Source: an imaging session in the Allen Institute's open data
# Deep visual cortex falls quiet when a mouse stops to drink

A running mouse sees a picture change, brakes, and licks for water. In this recording, excitatory cells deep in its primary visual cortex answered the change with a burst and then went almost silent for about a second. The next picture arrived on time, in front of an open eye, and on four occasions out of five not one of the 120 cells responded detectably, twice as often as for an ordinary repeat. The response came back when the mouse began to move, even though it was still licking.

Later the same mouse stood still for six minutes without working, and the circuit did something quite different. It became more active, fired most strongly just after the pictures had gone, and answered a change only about a third as strongly as before. Standing still thus came with two different cortical states, and both carried a poorer picture of the screen than running did. All measurements below come from one session in one mouse.

## The circuit and the task

Primary visual cortex receives the eye's signals through the thalamus, mainly in layer 4. Layer 5, just beneath, sends results to other cortical areas and to structures that guide movement. The cells here lay 375 micrometres deep, probably near the top of layer 5, although depth is the only evidence for the layer. They carried the calcium indicator GCaMP6f and were imaged 31 times a second. Some of the 120 outlines counted as cells are probably dendrites. An "event" is a detected rise in calcium, which probably favours bursts over single spikes. A cell counts as active on a flash if it has an event 60 to 330 milliseconds after onset. The neuropil is the mesh of axons and dendrites between the cell bodies.

The mouse, a 99-day-old male, had seen the same eight photographs in 13 earlier sessions. For an hour, one picture at a time flashed for a quarter of a second, with half a second of grey between flashes. Licking when the picture changed earned water. Occasionally a repeat was left out. Five minutes of grey screen came before and after the task, and the session ended with ten showings of a 30-second film.

While working, the mouse ran at about 32 centimetres per second and caught 117 of 139 changes, with a median reaction time of 0.40 seconds. It also licked during 16% of the later repeats in a series. Between minutes 47 and 57 it ignored 61 changes in a row, and then it went back to work.

## A change recruits about eight cells, a repeat about one

By a strict count of events, half of the cells, 60 of 120, responded to at least one picture, and 38 of those responded to only one. During work, a change activated 7.6 cells on average and a repeat 1.3. A typical responsive cell answered its best picture 39% of the time when it appeared as a change, and 4% of the time when it was a repeat. Total fluorescence, which includes the neuropil's glow and signals too small to count as events, showed a milder contrast of 2.7-fold.

Each cell answered its best picture with its own delay. The median cell reached half of its peak about 90 milliseconds after onset, and the middle 80% of cells did so between about 75 and 205 milliseconds. The order held between separate halves of the trials (rank correlation 0.89). By 160 milliseconds, well before the lick, the population's fluorescence identified a new picture 86% of the time.

Because each cell says so little, reading the picture takes dozens of them. On held-out changes, where guessing gives 12.5%, ten random cells gave 44% correct, forty gave 84%, and all 120 gave 99%. The best twenty gave 89%. Repeats were read at 79% from fluorescence, the measure used below, but at only 48% from events. The neuropil alone did about as well as the cells, at 77%, so this information belongs to the local tissue and cannot all be credited to the cell bodies. The cells said less about the mouse's choice. During work, caught changes recruited 7.9 cells and the 22 missed ones 5.7. That difference was not statistically secure, although the summed size of events was about 50% greater on caught changes.

The preference for change is a standard result. Hu and colleagues (2021) showed in a network model that synapses which weaken with use can account for it: repetition tires one set of inputs, and a different picture arrives through rested ones.

## The circuit goes quiet during a drink

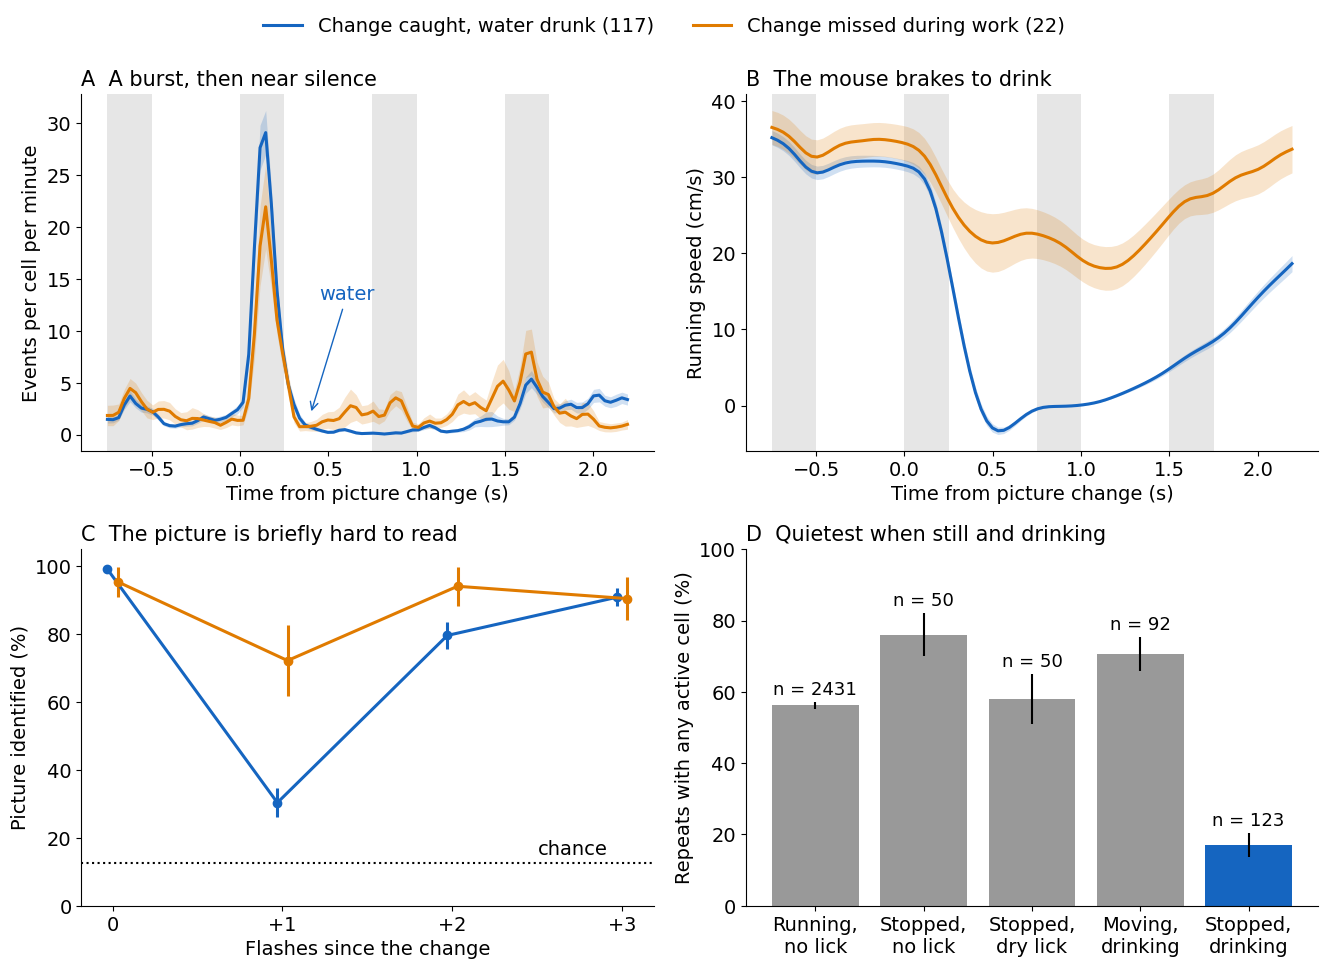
Grey bands in the figure mark the pictures; shading and error bars are standard errors. After a caught change, activity fell from 1.6 events per cell per minute beforehand to 0.3 between 0.5 and 1.25 seconds after the change. The next flash fell inside this trough and activated 0.2 cells. After a change that the mouse missed during work, the equivalent flash activated 1.2, much like any repeat. No cell at all responded on 82% of the flashes after a reward, against 33% after a miss and 42% of ordinary repeats. The picture could be identified 30% of the time after a reward and 72% after a miss, although calcium lingering from the change makes the size of this loss uncertain. One flash later, identification was back to 80%.

Fatigue from the preceding burst does not explain this, since the silence was equally deep after the weaker and the stronger half of the bursts. Nor does the eye. It blinked on one of 112 such flashes, its opening was typically within 1% of its earlier size, and the loss was as large when gaze held steadiest. Sideways brain movement was only a micrometre or two. A small shift in focus cannot be excluded, but the neuropil, which should be less sensitive to focus, also lost about two thirds of its response.

The silence went with standing still and drinking together. When the mouse had just stopped but was not licking, a repeat activated about three cells. When it was still drinking but had begun to move, and its licking was slowing, a repeat activated 2.1. When it was both stationary and drinking, the figure was 0.2. On the 14 occasions when it stayed still through the second flash after a reward, that flash was silenced too, with 0.1 active cells. The trough therefore did not simply end at a fixed time.

Licking a dry spout did not reproduce the silence. On 50 flashes the mouse stood still and licked without water, and at least one cell responded on 58% of them, about as often as during running and far more than the 17% during a stationary drink. The 16 flashes with the fastest dry licking activated 0.9 cells and gave weaker fluorescence responses, so licking may contribute. This session cannot separate the water itself from the sustained licking and posture that go with it.

Electrical recordings in this task have found that suppression dominates reward-related activity in visual cortex, most of all in the primary area, and they too could not separate water from licking (Souza and colleagues, 2026). One guess at the mechanism is that stopping withdraws the support that running gives to visual responses, while a signal tied to drinking recruits local inhibition. The suppression could equally be inherited from the thalamus, since in those recordings it was concentrated in layer 4 and in presumed inhibitory cells. Neither inhibitory cells nor the thalamus were recorded here.

## At rest, the cells fire late and the early response shrinks

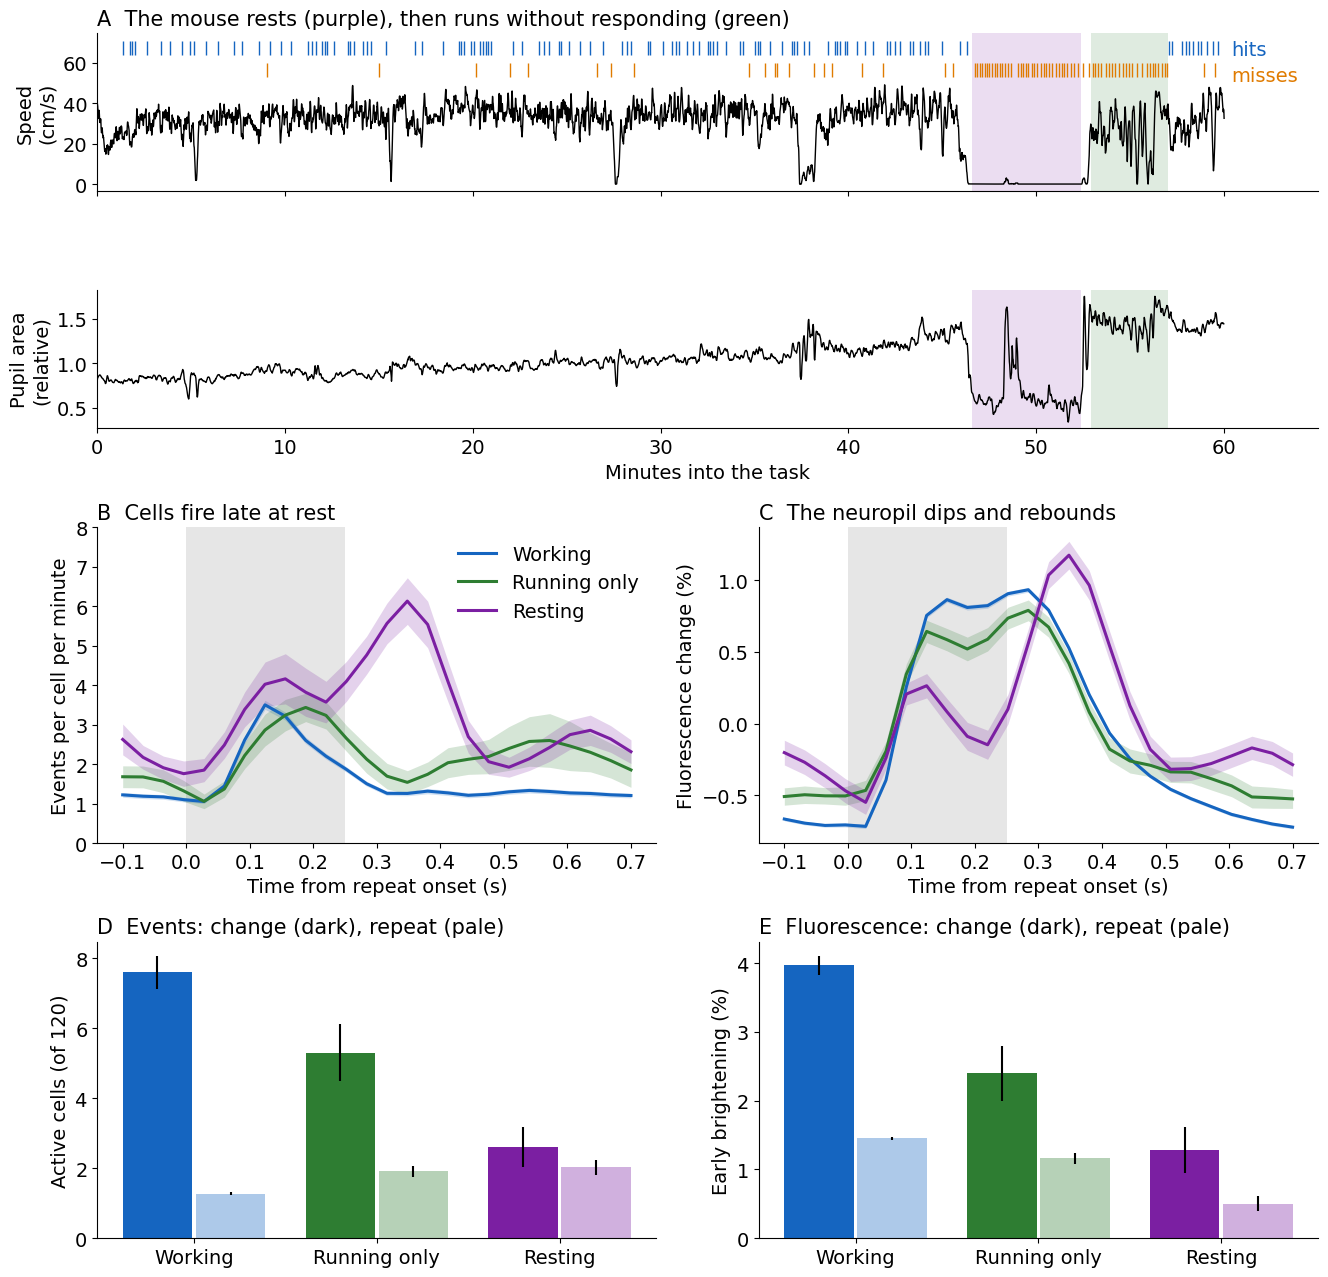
The mouse's ten-minute lapse had two parts. For about six minutes it rested, and its pupil shrank to 58% of its typical working area. For about four more it ran, with short pauses and a wide pupil, but still ignored every change. The two periods were adjacent and equally unrewarded, so comparing them helps to separate bodily state from taking part in the task.

Rest did not make the cells quiet. They produced 3.2 events per minute, against 2.1 during the earlier work and 3.0 during the unresponsive running. What changed was their timing. During work, the response to a repeat peaked 130 milliseconds after onset. At rest the largest peak came at about 360 milliseconds, a tenth of a second after the picture had vanished. Activity around that moment was 5.3 events per cell per minute, against 1.2 when the mouse ran during work and 1.5 when it ran without responding. Twenty-eight cells individually showed the late increase. The neuropil rose, dipped while the picture was still on, rebounded, and rose weakly once more, with peaks roughly a quarter of a second apart.

The resting circuit marked changes only faintly. A change activated 2.6 cells and a repeat 2.0. Once the mouse ran again, the figures were 5.3 and 1.9. The preference for change had not vanished, however. In the first third of a second, total fluorescence rose 1.3% for a change and 0.5% for a repeat, against 4.0% and 1.5% during work. Both responses had shrunk to about a third and kept their ratio, so the process that favours a new picture seems to keep working at rest, at lower gain and against a busier background.

Identification of repeated pictures fell to 47% at rest and recovered to 81% with running, before the mouse had resumed the task. A readout fitted to the resting period alone did no better, which argues against a mere change of code.

Two things follow. A usable picture signal and a clear change signal were not enough to make this mouse lick, so its failures while running may have arisen elsewhere, although the change signal was 40% smaller than the 8.8 cells seen on caught changes late in the session. And drowsiness is not the whole explanation for the resting pattern. In shorter pauses with a normal-sized pupil, most of them also within the lapse, the late activity was nearly as high and identification just as poor, at 44%. Immobility predicted the state better than the pupil did.

Visual stimuli are known to set off 3 to 5 hertz oscillations that reduce responsiveness in mouse visual cortex (Einstein and colleagues, 2017), and familiar stimuli are especially effective at evoking rhythms near 5 hertz (Gao, Lim and Chubykin, 2021). The dip and rebound here could be such a cycle of inhibition and release. Because every picture lasted a quarter of a second, however, a rebound cannot be told apart from a response to the picture's disappearance.

## Twelve cells fire in the gaps

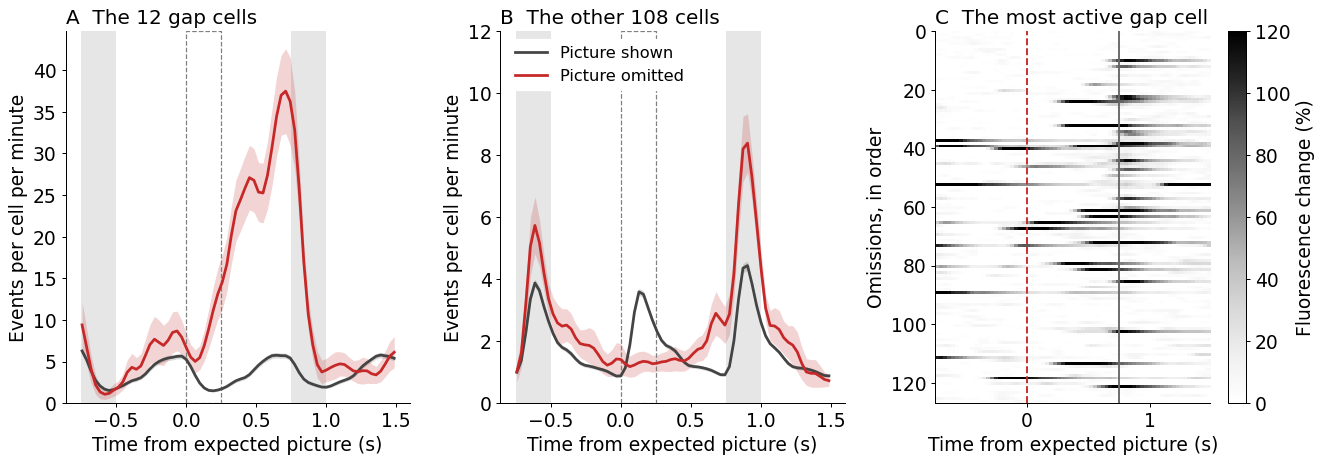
Twelve cells, a tenth of the population, became more likely to fire when a picture was omitted. As a group they ran opposite to their neighbours even during ordinary flashing, dropping below 2 events per minute during a picture and climbing to about 6 by the end of the grey interval. When the picture failed to come, they went on to reach 35. Its return cut them back to 4 within 300 milliseconds. Running speed hardly changed during the gap. These cells were not a wholly separate class, since at least three also responded strongly to one particular picture when it appeared as a change.

The signal was large and very unevenly shared. Counting the size of events as well as their number, the whole population was 2.4 times as active late in an omission as it was in response to a repeated picture. Two cells supplied 62% of the extra activity. One was the most active cell in the field, responsible for 11% of all activity in the task. Even so, it fired on only 36% of omissions, in large bursts at varying times, so the smooth ramp exists only in the average. The other seemed to depend on which picture had been showing: it fired on 6 of 11 omissions of one picture and none of 10 omissions of another. It also answered 12 of 15 changes to a third picture.

These cells did not jump at the moment the picture was due, as a detector of broken expectations might. Their behaviour looks more like escape from inhibition that most pictures renew. Simple release may not be sufficient, though, because omissions drove them two to three times harder than a steady grey screen did during a brief spell of running just after the task. A rebound, or a build-up of anticipation, could supply the rest.

In the upper layers, this ramping pattern is typical of VIP inhibitory neurons and is not prominent in excitatory cells (Garrett and colleagues, 2020). Electrical recordings find ramps through omissions across visual cortex, without a response locked to the missing picture (Nitzan and Buzsáki, 2025). Here a few deep excitatory cells carried such a ramp strongly enough to dominate the local average.

The mouse's licking resembled the picture responses more than the ramp. It licked during only 5% of omissions, but during 47% of the flashes that came next. Those flashes activated 3.4 cells, partway between a repeat and a change, as expected if tired synapses recover during the gap and make an old picture look new.

## The film wakes cells that the task leaves idle

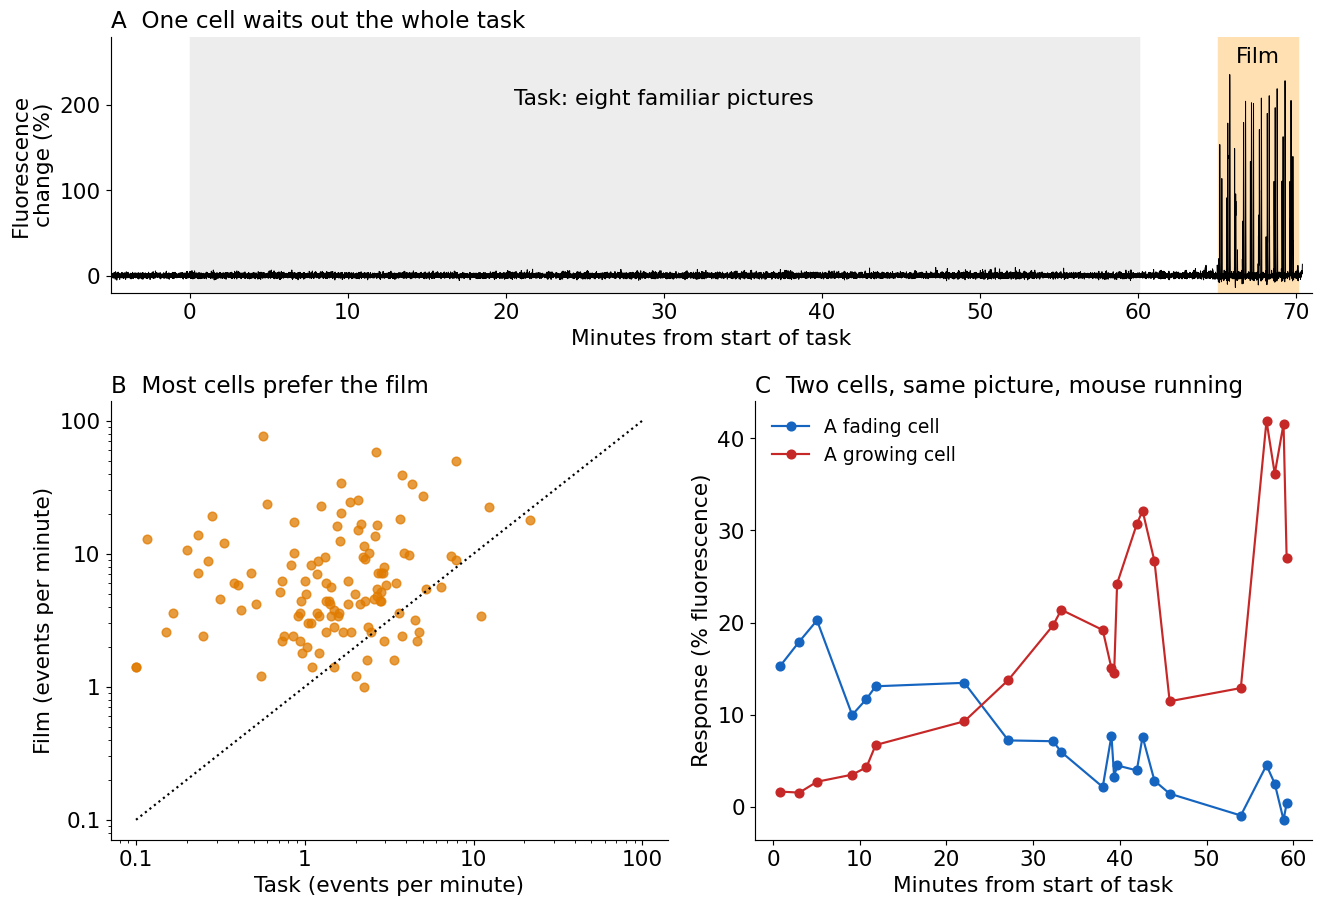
The sparse activity of the task did not reflect an inability to fire. The film raised the average rate fourfold, from 2.3 to 9.3 events per minute, and 106 of 120 cells were more active. Ninety-three followed the film repeatably, including 43 of the 60 not counted as picture-driven. A cell's activity in the task hardly predicted its activity in the film (rank correlation 0.16). The most extreme cell never brightened by more than about 12% in the first 70 minutes, and then brightened by about 150 to 235% on every one of the ten showings.

Running does not account for the increase. The rate was 9.0 during the first three showings, when the mouse hardly moved, and 9.4 during the remaining seven. Slow drift does not account for it either, since the last seven minutes of the task gave only 2.6.

The film offers motion and far more varied content, so it is more likely to contain each cell's preferred feature. Long familiarity is also known to reduce responses to the task pictures (Garrett and colleagues, 2020). This session cannot separate those causes. It does show that many cells which look unresponsive in the task are working visual neurons, although cells that never lit up at all would have gone uncounted.

## The cells that report a picture shift within the hour

Among the 60 picture-driven cells, 17 changed their response steadily over the first 46 minutes, even when only flashes during running were compared. Ten grew and seven faded. The last panel above shows two cells that preferred the same picture. Between the first and last quarter-hours of that period, one fell from a 15% brightening to 5%, while the other rose from 3% to over 20%. The population was steadier than these members. A readout built from the first quarter-hour still identified 72% of repeats late in the task, against 81% for one built from the late period itself.

This need not be learning. Pupil area during running grew by 37% over the same interval, and slow changes in behavioural state are known to contribute to apparent drift in visual cortex (Sadeh and Clopath, 2022). The imaged field also slid sideways by about 45 micrometres during the task, so some change of focus is plausible. All seven fading cells preferred the same picture, which would fit a weakening shared input, but five lay close together and may share some light. This is the least certain of the findings.

## What the session suggests

With the same eight pictures on the screen, this patch of cortex gave a sparse and accurate report during running, a late and blurred one during rest, and a very faint one while the mouse stood drinking. Its preference for a new picture survived rest, but the response that carried it was much smaller. The drinking silence rests on more than a hundred rewards, whereas the resting state rests mainly on one episode. Whether either is general in deep visual cortex needs other mice, and delivering water to moving and stationary animals would test most directly what causes the silence.

